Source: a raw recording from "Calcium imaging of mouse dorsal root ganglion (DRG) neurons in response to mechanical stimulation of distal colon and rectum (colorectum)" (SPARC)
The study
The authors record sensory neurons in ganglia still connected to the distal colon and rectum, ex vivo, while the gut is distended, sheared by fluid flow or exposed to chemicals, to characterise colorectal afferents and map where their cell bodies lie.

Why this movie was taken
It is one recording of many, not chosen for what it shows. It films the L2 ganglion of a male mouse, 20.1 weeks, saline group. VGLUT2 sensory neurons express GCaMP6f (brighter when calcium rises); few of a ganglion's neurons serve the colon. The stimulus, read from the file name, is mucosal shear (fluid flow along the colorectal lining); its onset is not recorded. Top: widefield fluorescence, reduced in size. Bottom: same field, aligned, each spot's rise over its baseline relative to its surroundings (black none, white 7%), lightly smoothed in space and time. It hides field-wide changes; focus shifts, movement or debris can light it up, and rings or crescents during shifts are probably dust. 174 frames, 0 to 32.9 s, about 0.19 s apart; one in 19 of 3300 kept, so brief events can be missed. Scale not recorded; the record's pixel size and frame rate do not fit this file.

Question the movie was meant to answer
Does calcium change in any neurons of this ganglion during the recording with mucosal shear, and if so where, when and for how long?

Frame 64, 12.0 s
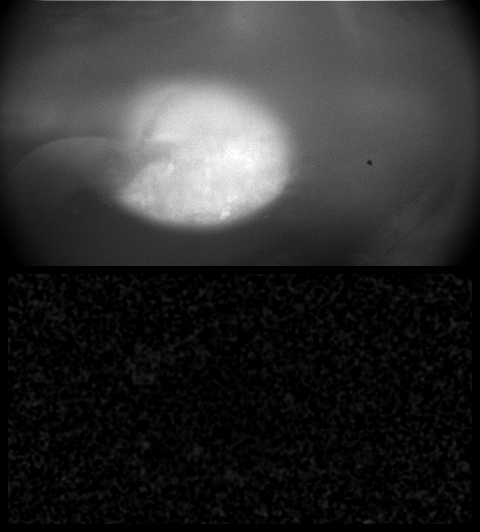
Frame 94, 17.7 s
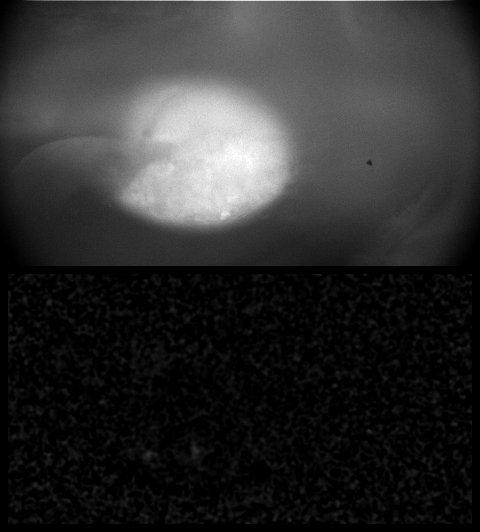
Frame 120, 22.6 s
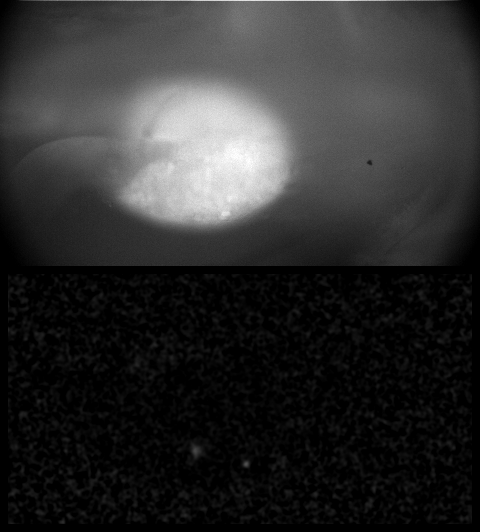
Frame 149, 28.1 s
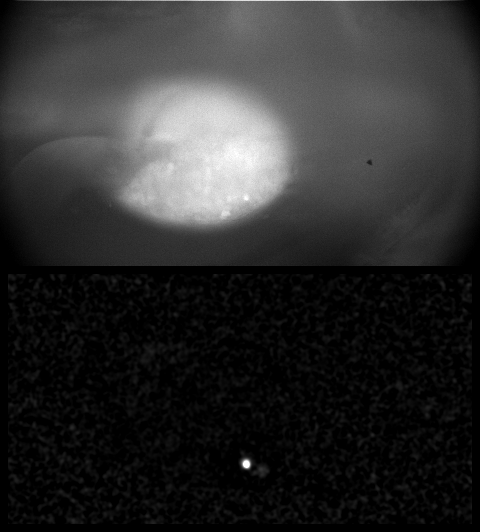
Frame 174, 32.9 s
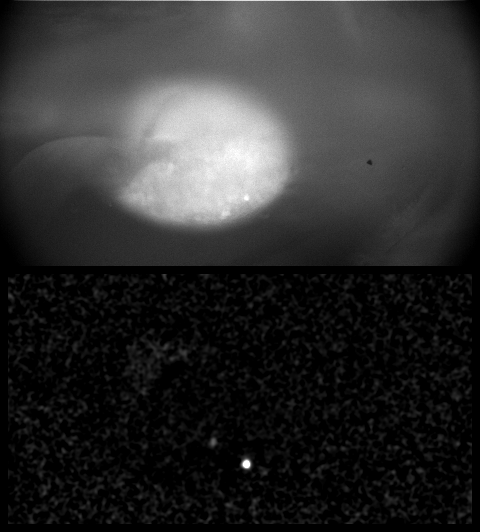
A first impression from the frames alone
Separate, mostly growing calcium rises give way to a sustained climb in one soma. Seen: the kymograph shows an isolated faint rise near 16.9 s, then a spaced series at about 19.8, 20.7, 22.2 and 23.6 s. The rises mostly grow and the gaps partly clear (most clearly near 24.2 s), before a steep climb with a dip near 26.5 s reaches the display ceiling by about 27 s. Established: spikes open somatic calcium channels, and GCaMP6f sums bursts that arrive faster than clearance. Inference: the neuron passes from a bursting or oscillatory regime into continuous firing, as if crossing a threshold. Membrane-potential oscillations, a growing peripheral drive, sensitisation or calcium release from internal stores could each do this. Neither a single stimulus-locked burst nor smooth drift fits the stepped sequence. The event is unique in the movie and has no stimulus timestamp.

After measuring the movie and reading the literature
A ganglion neuron's calcium flashes merge into plateau
One neuron in a mouse sensory ganglion gave a few separate calcium flashes, then climbed in steps to a high level that lasted to the end of the film, most likely because it fired faster and its signals piled up, though firing itself was not recorded.

First, what could not be tested: no spikes, stimulus times or full-rate trace are available, so cause and mechanism are inferred from one cell in one trial.

One small cell body in the sharper half of this L2 ganglion is quiet for 16 s, brightens briefly and recovers, brightens again several times, then climbs to a level held to the end. The sequence is in the raw fluorescence. Peaks are 2.4, 2.0, 2.9, 4.6 and 4.6% over the surroundings between 16.7 and 23.4 s, against 0.35% noise; the climb passes 11.9% at 25.9 s, dips to 7.1% and settles near 21%. Spacing is uneven.

The rises belong to the cell. Control spots peaked at 1.7% at most; movement could produce about 0.16%; bright neighbours do not share the rises; early rises and plateau have one footprint. A smooth ramp fits poorly. A simple peak count did not separate the cell from controls; size and duration do.

The likeliest meaning is ordinary. The same group recorded voltage and GCaMP6f together in such neurons: single spikes give transients that clear in 1-2 s and pile up above 0.5 Hz. The first rise is sudden and decays with tau 0.5 s, though at 2.4% it is under their 3% criterion. Random spikes at a smoothly rising rate reproduce the early rises in 21-37% of simulations, so no oscillator is needed there.

The late climb fits this reading less well. Linear summing would need 11-17 spikes per second, or 5.6-8.6 if the time base is doubled, above the roughly 5 Hz reported for these afferents. Estimated drive is better described by two steps, near 25 and 27 s, than by a ramp. A nonlinear indicator, spike clusters, a step in gut input, an intrinsic switch or extra calcium could each account for that. I therefore put rate plus summation at about 65%, an intrinsic switch near 12%.

Whether shear caused it is open. The soma was silent in the distension movie of the same ganglion, as a mucosal afferent would be, but that is one trial each. Tissue shifts coincide with the first rise and the climb; the test is borderline and post hoc. The time base may be off by two.

The build-up is clear in 1 of 16 traced cells and in 0 of 5 other movies; one cell of the same ganglion ran in reverse, sustained then separate rises. The nearest paper opened, PMC6513768, has the same signal and summation; what remains is this one example. Its Fig. 3C and Fig. 6 of PMC7991386 were not viewable and might show similar traces.

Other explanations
1. Intrinsic switch from oscillation or bursting to continuous firing, about 12%. For: the two-step fit. Against: five early rises, uneven gaps, early part matched by random spikes; no voltage data. A step in the input gives the same fit.
2. Stepwise peripheral drive from the gut: a cause that can sit inside the main reading, so not added to the total; perhaps 35% as the cause. For: two-step fit; tissue shifts near 16.4 and 24.6 s coincide with the first rise and the climb. Against: circular-shift null fractions 0.06 (downward shifts, 2 of 7 onsets) and 0.015 (any shift, 4 of 7), edges and onsets chosen after the event; a wider correlation test is null (0.17). Shifts at 8.3 and 30.5 s had no matching rise.
3. Store release, channel-independent calcium entry or a failing cell, about 15%. For: plateau too high for simple spike summing and held to the end. Against: fast onset, early clearing, ripple in the plateau.
4. Motion, focus or debris, under 2%.
5. Sampling alias of fast regular firing, about 2%. The remainder is unexplained.

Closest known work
PMC6513768 (opened), nearest: same group, preparation and stimuli; simultaneous intracellular recording shows GCaMP6f transients track single action potentials, sum above 0.5 Hz, resolve to 4 Hz and not at 8 Hz. Same: the signal and the summation. Left as new: only one self-paced example of separate rises followed by a stepped plateau in one trial; Fig. 3C (shear response) was not viewable and could show one.
PMC7991386 (opened): source; same summation.
PMC11017743 (opened by keyword): ongoing DRG calcium transients in vivo, block by lidocaine on the nerve, GCaMP6 saturating around 0.5 Hz; differs in GCaMP6s, inflamed paw, minutes-long traces.
PMC3081829 (abstract only): oscillations and spontaneous activity in injured DRG neurons; saline-group ganglion here.
PMC12140901 (abstract only): vascular motion triggers clustered firing after nerve injury; the three neighbours here did not co-vary.

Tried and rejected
Motion prediction, unaligned trace, neighbours, footprint, clipping, repeated frames: none explains the rises. Peak counting at 1% prominence dropped, does not separate soma from controls. Steadily shortening intervals: not seen. A smoothly graded drive for the whole sequence: disfavoured by the two-step fit. Plain linear summing at known firing rates: too weak for the plateau in most settings tried. Stimulus timing from tissue shifts or background brightness: no clear onset. Time base from the distension movie's 5-s steps: inconclusive. Searches on bursting colorectal or visceral afferents found no described build-up.

